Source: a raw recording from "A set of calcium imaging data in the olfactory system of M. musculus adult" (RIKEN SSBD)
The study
In vivo two-photon GCaMP imaging of the adult mouse olfactory system (sensory neuron cell bodies, their axon terminals in glomeruli, and mitral/tufted cells), comparing activity during different kinds of nasal airflow and during odors at several dilutions.

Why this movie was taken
It is one trial of a series pairing an odor with periodic or continuous airflow; it was not chosen for what it shows and may be uneventful. It films mitral/tufted cells in the olfactory bulb (dendrites in glomeruli, inferred); GCaMP variant not recorded. Odor 'Hex' (hexanoic acid or hexanal) 1:100 and periodic airflow, one artificial sniff per 0.6 s, are inferred from labels and the series' signals. No stimulus or breathing trace exists; odor onset at about 54 s is inferred from other sampled trials. Both panels show the same 509 x 24 µm strip, 0.66 µm per pixel. Top: fluorescence, gray, fixed contrast, lightly smoothed. Bottom: dF/F against the 47-52 s mean, 4 µm blur: black no change, red +30%, yellow +80%, white +150% or more, blue -25%, cyan -50%. 207 frames, 0.106 s apart, each averaging 3 scans, cover 47.0-68.8 s of a 76 s recording. No motion or bleaching correction.

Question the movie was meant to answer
Does fluorescence along the strip change during periodic airflow and around the inferred odor time, and if so where, when and in which direction?

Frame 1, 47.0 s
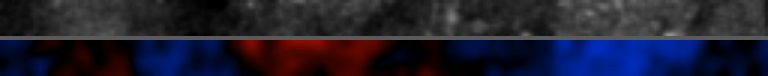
Along this strip of olfactory bulb, the GCaMP signal probably comes mainly from the apical dendrites of mitral and tufted cells, the bulb's output neurons. Sensory neurons that share an odorant receptor send their axons to the same glomeruli and release glutamate onto these tufts; depolarization and spikes let calcium in, so GCaMP brightens. Periglomerular and other inhibitory interneurons can suppress ongoing firing, so a glomerulus may also dim. Other work shows that mitral and tufted cells follow inhalation, sometimes dimming to clean air alone [PMC6597857], and that some sensory neurons fire to mechanical stimulation such as airflow [PMC7198493]. The trial asks how hexanoic acid or hexanal, expected near 54 s, changes activity already paced by artificial sniffs every 0.6 s.

Now, before the odor, the cells are not uniformly at rest. Three brighter patches, roughly 50 to 100 µm wide, are the size of mouse glomeruli, with dimmer tissue between them. The dendrites in the middle patch sit about 8% above their 47-52 s mean on average, while those in the last, some 200 µm away, sit about 14% below theirs. That baseline spans about eight sniffs, so the two glomeruli are perhaps at different phases of the airflow cycle; spontaneous activity, slow drift or tissue movement could also explain one frame.

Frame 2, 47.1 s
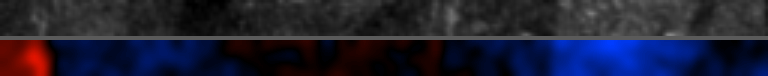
The dendrites at the near end of the strip, short of the first glomerulus-sized patch, gain calcium abruptly: a zone about 35 µm wide goes from near its mean to about 17% above it, and to almost 30% at its edge, in one 0.1 s step. There a narrow process appears where none was visible before. A burst in a neuron whose resting GCaMP signal is too low to show the process would look like this. The rest of the tissue shifts sideways by less than half a micrometre, so sideways movement is an unlikely cause; movement in depth confined to this zone is harder to exclude. Neither first nor last patch rises with it, so this is probably a private burst rather than a shared airflow response.

Meanwhile the middle glomerulus falls from about 8% above its mean to near it, a loss small enough to be calcium clearing or noise. The last glomerulus stays about 16% low, so its dimming is more than one-frame flicker. The inferred odor is still 7 s away, so none of this is an odor response.

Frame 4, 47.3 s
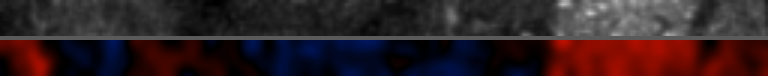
The mitral and tufted cell dendrites in the last glomerulus take up calcium together: their GCaMP signal climbs from about 16% below the mean to just above it, then to about 17% above, all within 0.2 s. The rise fills the roughly 100 µm patch up to its borders, and bright spots inside gain signal without shifting, so shared input explains it better than sideways tissue movement. Tissue just beyond the dark cleft and dendrites just past the first patch rise with it, by about 5-10%, while the middle glomerulus stays slightly below its mean.

The likely driver is an artificial sniff: airflow would excite the sensory neurons of this glomerulus, and their glutamate release would depolarize all its tufts at once. A spontaneous burst is possible; repetition every 0.6 s would decide. The earlier low signal now looks more like a trough between calcium rises than lasting suppression. The near-end zone is already fading.

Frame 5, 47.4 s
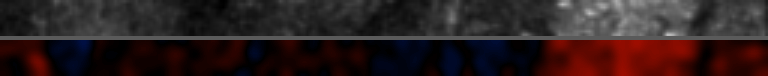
The dendrites of the last glomerulus are at the crest of their calcium rise. Their GCaMP signal stops climbing and barely changes, from about 17% to 15% above the mean, across the whole patch, with its bright spots in place. That fits a brief volley of sensory input: entry has slowed until it roughly matches clearance. One frame cannot show whether the cells will hold this calcium. If a sniff drove the rise, the patch should fall and then climb again about 0.6 s after it.

At the near end of the strip, the zone that jumped at 47.1 s is fading, now about 5% above its mean, with a stronger remnant along the narrow process at its edge. A fast rise followed by loss over about 0.3 s is the shape of a calcium transient after a burst. The middle glomerulus remains near its mean, so it does not share this crest.

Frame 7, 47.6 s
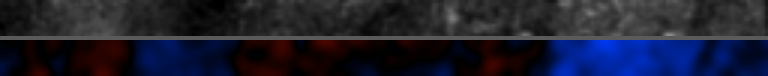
The dendrites of the last glomerulus now lose the whole calcium rise: their GCaMP signal falls from about 15% above the mean to near zero, then to about 16% below, in roughly 0.2 s. The fall fills the same patch as the rise, and its bright spots dim in place. Tissue beyond the cleft and dendrites past the first patch follow more weakly. Low at 47.0-47.1 s, high at 47.3-47.4 s and low again now is about one artificial sniff cycle, so airflow-paced input is more plausible. Glutamate release probably stops between sniffs, perhaps helped by periglomerular inhibition, while pumps clear calcium. One cycle proves no rhythm; a rise near 47.8-47.9 s would support it.

The drop is fast but within reach of a fast sensor: quick GCaMP variants lose half their signal in roughly 0.14-0.28 s in fly visual neurons [PMC10060165]. Rhythmic movement in depth could still contribute, which fixed spots cannot exclude. The middle glomerulus rises by about 5% as the last one falls, and the near-end surge has essentially gone.

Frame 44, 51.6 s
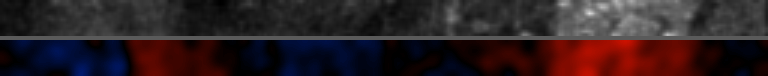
The output-neuron dendrites in the last glomerulus are cycling in calcium once per artificial sniff, as the airflow hypothesis predicted. From 47.7 s every cycle repeats, about 0.6 s apart: their GCaMP signal swings from about 15-19% below the mean to 11-21% above it, and between the highs at 50.9 s and 51.4-51.5 s it falls to 17% below. The troughs do not deepen, so this is sustained pacing without a falling floor. In matched trials of this series with continuous airflow, this glomerulus loses most of the rhythm, which points to pulsed airflow as the driver.

Other tissue has its own phase. The dendrites just past the first patch, and those beyond the last cleft, rise and fall with the last glomerulus at about a third of its swing. The first and middle patches also cycle weakly, but peak about 0.2 s later, near 51.1-51.2 s in the latest cycle. Receptor-specific differences in airflow sensitivity, delay or inhibition could stagger them. Rhythmic movement in depth could also produce unequal phases, though bright spots in the last glomerulus stay in place. All this precedes the inferred odor.

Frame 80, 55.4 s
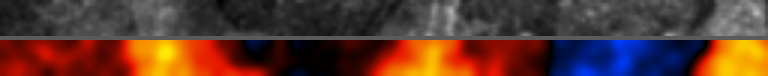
Odor has probably reached the nasal epithelium and now strongly excites selected glomeruli. Between 54.7 and 54.9 s, dendrites beyond the last cleft go from near baseline to about 150% or more, the ceiling of the scale, and those just past the first patch reach about 100%. Tissue between the narrow processes and the last glomerulus joins at 54.8 s, rising about 30-40%. The zone of narrow processes itself follows 0.1-0.2 s later, peaking near 75% at 55.1 s. Weaker receptor affinity or polysynaptic drive could cause that lag. The strongest zones are falling by 55.4 s, still about 50-65% up, as expected if input wanes between sniffs. Odor responses in matched continuous-airflow trials also pulse about every 0.6 s, so the odor delivery may be pulsed too.

The last glomerulus, strongly airflow-paced until 54.5 s, peaks only about 3% above its mean on the expected beat at 55.1 s, against 10-20% before, while the trough just before is no deeper than usual. Its peak is thus capped first; lateral inhibition from excited neighbors may do this, but one cycle cannot settle it. The first patch and the near-end zone rise about 15-20% only at 55.4 s; the middle one barely responds.

Sharp borders and fixed landmarks make movement an unlikely cause of these large rises. The tissue beyond the cleft, which I treated as a weak follower, now looks like a separate glomerulus.

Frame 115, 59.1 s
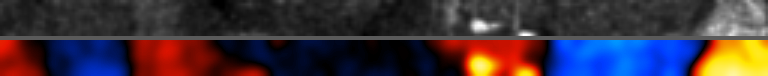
The odor response has sharpened: some glomeruli keep pulsing every 0.6 s while others fade or fall silent. Dendrites beyond the last cleft still surge to about 150% at 58.5-58.7 s and stay about 60% up between pulses, and those just past the first patch still cycle, with peaks down from about 85% at 55.7-55.8 s to 65%. The narrow processes before the last glomerulus, which peaked near 60% at 55.7-55.8 s, now reach only about 10%, probably through receptor adaptation or growing inhibition.

The last glomerulus now stays about 13-29% below its mean throughout the cycle, and its swing has shrunk from about 32% to 14%. Ongoing inhibition fits: in other mice, suppression of mitral and tufted cells survived GABA-B blockade and vanished when glutamate receptors were blocked, pointing to circuits downstream of the sensory terminals [PMC8578712]. Reduced sensory input could look the same here. Bleaching cannot explain it alone, because the middle patch stays near its mean. After its brief rise at 55.4 s, the first patch has fallen about 10% below its mean and nearly lost its rhythm. Shared movement in depth could not easily quiet one glomerulus's rhythm while others keep pulsing.

Beside the suppressed glomerulus, two compact structures build up calcium pulse by pulse. One, about 12 µm wide with a tapering process, climbs from about 40% at 55.1 s to near the 150% ceiling by 58.0 s and stays about 80% up between pulses. It is perhaps an external tufted cell body. Tissue around it pulses to about 60%. Neighboring landmarks hold position, so lateral movement is unlikely.

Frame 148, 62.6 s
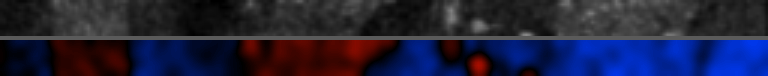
The odor drive has ended, and the bulb is returning to airflow pacing with an after-effect. The last odor pulse comes at 60.4-60.5 s, and the excited dendrites then lose their calcium to near baseline by 61.0-61.1 s, with a time constant of about a quarter second. Dendrites beyond the last cleft, which surged to about 150%, now stay 15-20% below their mean, without a clear peak. The narrow processes lie 10-12% low and those past the first patch about 5%. The most strongly excited tissue is now depressed, so receptor adaptation, presynaptic inhibition of sensory terminals or afterhyperpolarization probably outlasts the odor. Uniform bleaching fits poorly, because the middle patch peaks about 8-11% above its mean, as high as before odor or higher.

The last glomerulus is released from suppression as its neighbors quiet. At 61.4-61.7 s it already climbs from 24% below its mean to 8% above, a full pre-odor swing on a lower floor, and it repeats this at 62.0-62.3 s. Recovery within one or two sniffs supports fast inhibition tied to the odor drive, though returning sensory input fits too. The middle patch still lags, dipping as this glomerulus peaks.

At 60.9 s the near-end zone jumps to about 32%, and the narrow process that appeared at 47.1 s lights up again in the same place. That supports a calcium burst there rather than a displaced dendrite. The putative external tufted cell holds about 20% above its mean, so its calcium is clearing slowly.

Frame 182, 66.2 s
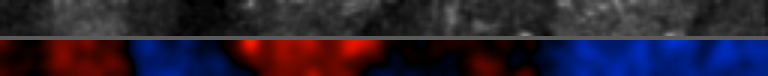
The last glomerulus keeps its regained airflow rhythm: within one sniff its dendrites climb from about 19% below the mean at 65.6 s to 14-15% above at 65.8-65.9 s, then fall back, matching the pre-odor swing. Swings since 62.7 s have all been close to pre-odor size, while the peaks have edged up from about 8% at 62.2 s. The airflow drive itself therefore came back quickly; a small offset, perhaps residual inhibition or slow drift, fades over seconds.

Recovery is uneven. Dendrites beyond the last cleft still sit about 15% low with hardly any sniff peak, so the after-effect persists where odor drove calcium hardest. Those just past the first patch again cycle weakly, from about 9% low to near baseline.

The middle patch now overshoots: its sniff peaks have grown to 15-18% above its mean, about twice its pre-odor peaks or more, while its troughs stay near the mean. The first patch has its rhythm back, peaking 10-12% up. Both crest as the last glomerulus empties. Relief from inhibition or a rebound in excitability could enlarge these peaks; rhythmic movement in depth remains possible but would not obviously grow after odor. The putative external tufted cell has fallen to about 10% up, nearly cleared of its odor-evoked calcium.

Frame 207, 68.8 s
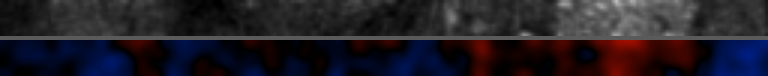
Airflow still paces the bulb at the end of the clip, while the odor's after-effect persists in the tissue it had excited most. The last glomerulus completes another sniff cycle: its dendrites peak about 9% above the mean at 68.3 s, drain over 0.3 s to about 20% below, then regain calcium abruptly by 68.8 s. Fast entry and slower clearance fit a synaptic volley. Peaks reached 19% at 66.5 s and have since slipped, so drive varies between sniffs.

The first patch peaks near 68.4-68.5 s and the middle one near 68.5-68.6 s, again about 0.2 s after the last: glomeruli are staggered rather than strictly opposed, probably by differing input latency or inhibition. The middle one still reaches 15-18%, keeping its enlarged swing. One rigid movement in depth explains such intermediate phases poorly.

Dendrites beyond the last cleft remain about 10-15% low and those past the first patch about 5-10% low. Both now show only small peaks in step with the last glomerulus, as at 67.7 and 68.3 s beyond the cleft, where the deficit is slowly shrinking; that favors a fading depression over bleaching, which would not recover. Tissue around the putative external tufted cell still pulses to 15-20%, so its activity had not simply subsided.

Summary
Mitral and tufted cell dendrites collect glutamate from sensory axons in glomeruli, and GCaMP reports the resulting calcium. Before odor, the last glomerulus cycled about every 0.6 s, from roughly 15-19% below to 10-21% above its mean. Matched continuous-airflow trials nearly lack this rhythm, so pulsed airflow probably drives it. The first and middle glomeruli cycled weakly, about 0.2 s later.

From 54.7-54.9 s, dendrites beyond the last cleft rose to about 150% or more and those past the first patch to about 100%, pulsing every 0.6 s until 60.5 s. By 59.1 s the last glomerulus was held 13-29% below its mean, its swing cut by more than half, perhaps by lateral inhibition. A putative external tufted cell built up pulse by pulse from 54.8 s to near the 150% ceiling by about 58 s, then collapsed around 61 s.

By 62.6 s the most excited dendrites had dropped below baseline, by up to about 20% beyond the last cleft, recovering only partly by 68.8 s. The last glomerulus regained its full swing by 61.7 s on a slightly lower floor. The middle glomerulus's sniff peaks then grew to about 15-18%, well above their pre-odor size.

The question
Yes: fluorescence changes during airflow and around the inferred odor time, in both directions depending on place. Airflow-paced rises and falls fill the last glomerulus throughout the pre-odor period. Odor-time increases begin at 54.7-54.9 s beyond the last cleft, past the first patch, in the narrow processes and near the putative tufted cell. The last glomerulus decreases, and so does the first patch after a brief rise at 55.4 s. The middle patch barely responds during odor. Decreases follow at 62.6 s in the tissue most excited. The near end shows brief, irregular bursts (47.1, 60.9 s), probably one neuron firing.

The movie answers where, when and in which direction clearly, but the cause only partly. Matched trials repeat the main odor responses and support pulsed airflow as the pacemaker. Odor pulses also appear there under continuous airflow, so pulsing during odor may come from odor delivery itself. Small slow decreases may include bleaching or drift, and because the sensor's true zero is unknown, percentages are relative.

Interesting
1. The putative external tufted cell's response grows over about six pulses, while the nearby narrow processes fade by 59.1 s; matched trials repeat the growth. Recurrent excitation or calcium summation between pulses could build it. The growth is clear; later growth is hidden by the display ceiling, and cell identity and mechanism are uncertain. Slower pulses, voltage imaging and cell-type-specific GCaMP would help separate these.

2. The last glomerulus loses most of its airflow swing during odor and regains it within one or two sniffs of the odor's end. Inhibition from odor-excited glomeruli, or reduced sensory input, could mask airflow signals. I am confident of the suppression, less so of the mechanism. In other mice such suppression survived GABA-B blockade [PMC8578712], so imaging the sensory axon terminals of this glomerulus, to see whether input itself falls, would be the better first test.

3. Glomeruli peak at staggered sniff phases even without odor, with a lag of about 0.2 s that is the same before and after it. Receptor-specific airflow sensitivity or inhibition could set each phase. Confidence is moderate, because movement in depth could contribute, although continuous airflow nearly abolishes the rhythm and odor nearly silences it in the first patch alone. Imaging a calcium-insensitive red marker and varying the airflow rate would test this.

4. The middle glomerulus ignores the odor yet pulses harder to airflow afterwards, also in a second periodic trial. Rebound excitability or relief from inhibition could explain it; the growth is clear, the cause a guess. Repeating it with odors that spare its neighbors would test whether their activity is needed.

